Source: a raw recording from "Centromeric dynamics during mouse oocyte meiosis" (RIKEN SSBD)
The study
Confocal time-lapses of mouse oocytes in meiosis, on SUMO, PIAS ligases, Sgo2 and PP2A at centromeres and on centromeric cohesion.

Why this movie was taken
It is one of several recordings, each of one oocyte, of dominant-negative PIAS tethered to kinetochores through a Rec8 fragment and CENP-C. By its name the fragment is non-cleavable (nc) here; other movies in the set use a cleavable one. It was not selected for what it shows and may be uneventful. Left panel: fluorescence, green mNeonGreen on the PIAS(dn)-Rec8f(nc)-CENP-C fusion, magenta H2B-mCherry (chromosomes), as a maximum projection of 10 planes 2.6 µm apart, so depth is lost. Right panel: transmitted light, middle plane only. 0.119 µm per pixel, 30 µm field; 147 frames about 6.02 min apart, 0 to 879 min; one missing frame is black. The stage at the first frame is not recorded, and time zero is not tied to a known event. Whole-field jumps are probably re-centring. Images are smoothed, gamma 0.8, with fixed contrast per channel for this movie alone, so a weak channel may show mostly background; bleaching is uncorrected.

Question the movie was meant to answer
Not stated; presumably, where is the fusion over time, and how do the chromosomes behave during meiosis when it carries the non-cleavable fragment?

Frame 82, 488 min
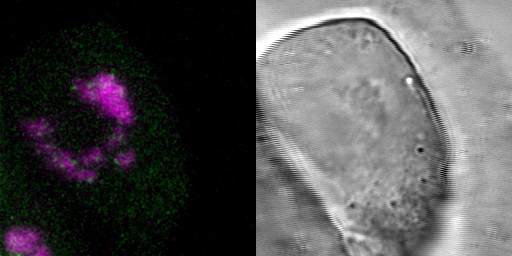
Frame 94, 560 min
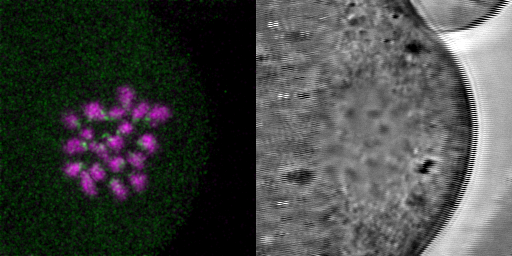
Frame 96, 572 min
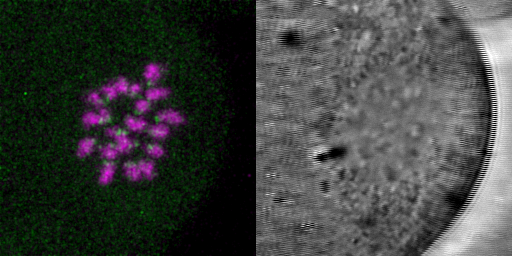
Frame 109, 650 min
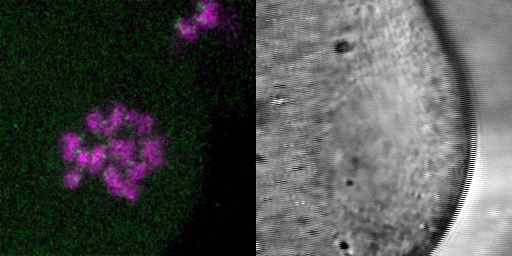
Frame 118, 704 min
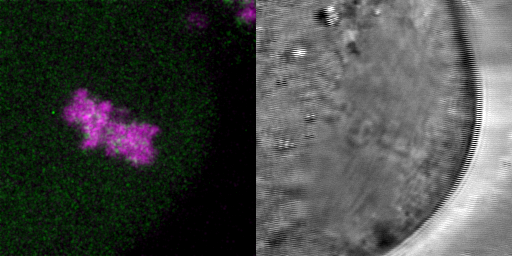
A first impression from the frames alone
Polar body chromosomes seem to keep brighter fusion foci than the egg's chromosomes. Frames: at 524 min discrete foci stand out on polar body chromosomes, while foci on the egg's chromosomes in the same image are weak. At 500 and 650 min the polar body chromosomes also look at least as well marked. Inference: bleaching predicts the opposite. The recording followed the polar body from about 385 to 488 min, while the egg's set was mostly outside the scanned field and should have been spared. Possible causes are different exchange with the cytoplasmic pool, different removal activity (phosphatase, proteolysis, SUMO-dependent turnover), or kinetochores disassembling differently in the two cells. Depth, clustering of polar body centromeres and unequal inheritance remain alternatives.

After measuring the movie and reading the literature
Polar body foci look brighter largely through contrast
In one mouse oocyte the glowing kinetochore dots in the discarded polar body look stronger than those in the egg largely because the cytoplasm around them is darker; above background a typical dot is equally bright in both, and an excess of about a quarter in the brightest dots remains unexplained.

What could not be tested comes first. The comparison rests on one oocyte and eight successive frames: none of five other movies opened shows both chromosome sets well in view after anaphase. Turnover needs FRAP, and single-centromere intensity needs z-stacks; neither is available.

After the first meiotic division one chromosome set stays in the egg and the other enters the polar body. The first reader thought the kinetochore-tethered PIAS fusion stays brighter in the polar body. In the green channel its foci do stand out, while the egg's sit in haze. The polar body's diffuse signal is about half the egg's, and focus over surroundings is 1.7-2.2 times higher there in 8 of 8 frames. Above local background the typical focus is equal: median ratio 1.01, higher in 4 of 8 frames. The visible impression is therefore largely contrast.

Some measurements go the other way. The brightest polar-body foci are about 1.25 times brighter (6-7 of 8 frames), and focus amplitude over local H2B is 1.3-1.6 times higher (7-8 of 8); the H2B-normalised difference persists against the re-centred egg. Total green over H2B disagrees, being higher in the egg in frames 83-87 and slightly lower in 88-90. When the egg set was brought toward the centre (frames 91-96) its brightest foci rose to the polar body's earlier values.

I looked for ordinary causes of the excess and did not establish one. Egg background added to the polar body hardly changed it. Egg chromatin was no sharper after re-centring, against defocus, though H2B rose about 8%. Clumping gave a split answer: the excess is larger in thick chromatin but smaller in crowded areas.

Could processing have produced the finding? A maximum projection can raise the egg's background, merge centromeres at different depths and hide focus differences; gamma and fixed contrast shape what the eye sees. These can produce the impression, and merging could produce the bright tail, but that is inferred.

Frames 106-112 do not settle it: the polar body is cut by the edge, with 4-14 foci per frame, and amplitude ratios vary in sign, although focus/H2B at the median is 1.46 in 7 of 7. Bleaching is undecided: the polar body had more exposure and its foci faded, but no rate or egg history was measured.

The record is silent. The likely paper, Ding et al. 2018, was identified by citation but not readable. The nearest opened paper, PMC12436617, shares pathway and stage but not this measurement.

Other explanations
1. Real slower loss of the fusion from polar-body kinetochores (about 15%). For: brightest foci 1.25x; focus/H2B 1.3-1.57x, persisting against the re-centred egg. Against: equal median amplitude; lower total green/H2B in frames 83-87; polar-body foci themselves fell from about 55 to 30 (75th percentile) over frames 72-90. Turnover itself is untested (needs FRAP).
2. Egg set at the field edge, depth or orientation: for, egg 90th percentile rises at frames 91-96; against, egg H2B is no sharper then. A change of stage or orientation could do the same. Needs z-stacks.
3. Clumped centromeres counted as one: mixed result.
4. Bleaching: the polar body was tracked while the egg was mostly out of view, so the reader's direction is right, and equal amplitude despite more exposure could even favour more fusion in the polar body. But no bleaching rate or egg history was measured, so this cannot be decided.
5. Unequal inheritance: frame 64, polar side median 25 (37 foci), egg side 17 (10 foci, cut by the edge); cannot be judged.

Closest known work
Nearest opened: PMC12436617 (search-term passages): mouse oocytes, meiosis I-II; cites Ding 2018 for SUMO/PIAS in pericentromeric cohesin after anaphase I. Same pathway and stage; no polar body versus egg kinetochore intensity in the passages read. PMC13679647 (passages): mNeonGreen-CENP-C in mouse oocytes; same type of tag, no such comparison in the passages read. PMC6063951 (passages at 'polar body'): centromere asymmetry biases which homologues enter the polar body; about segregation, not retention afterwards. PMC8629431 (passages): spindle-chromosome transfers; no such comparison in the passages read. Left as new: at most an unexplained excess of about 1.25x in the brightest polar-body foci of one oocyte.

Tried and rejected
The first peak detector returned almost no foci even on visible ones; discarded. The replacement finds 37 foci on the polar side of frame 64 and about 50-60 in the centred egg set. Blur scales: at sigma 0.7 and 1.0 medians are close; at sigma 1.5 the polar body is higher (24.6 against 20.8) though below the re-centred egg (28.8). Synthetic spots merged by maximum came back lower in the egg (20.4 against 28.5), equal when added; but real egg background added to the polar body changed the excess little, so masking was rejected as its cause. Egg defocus was tested by H2B edge sharpness and not supported; clumping gave mixed results. My earlier statement that egg H2B did not change on re-centring was wrong: it rose about 8%.

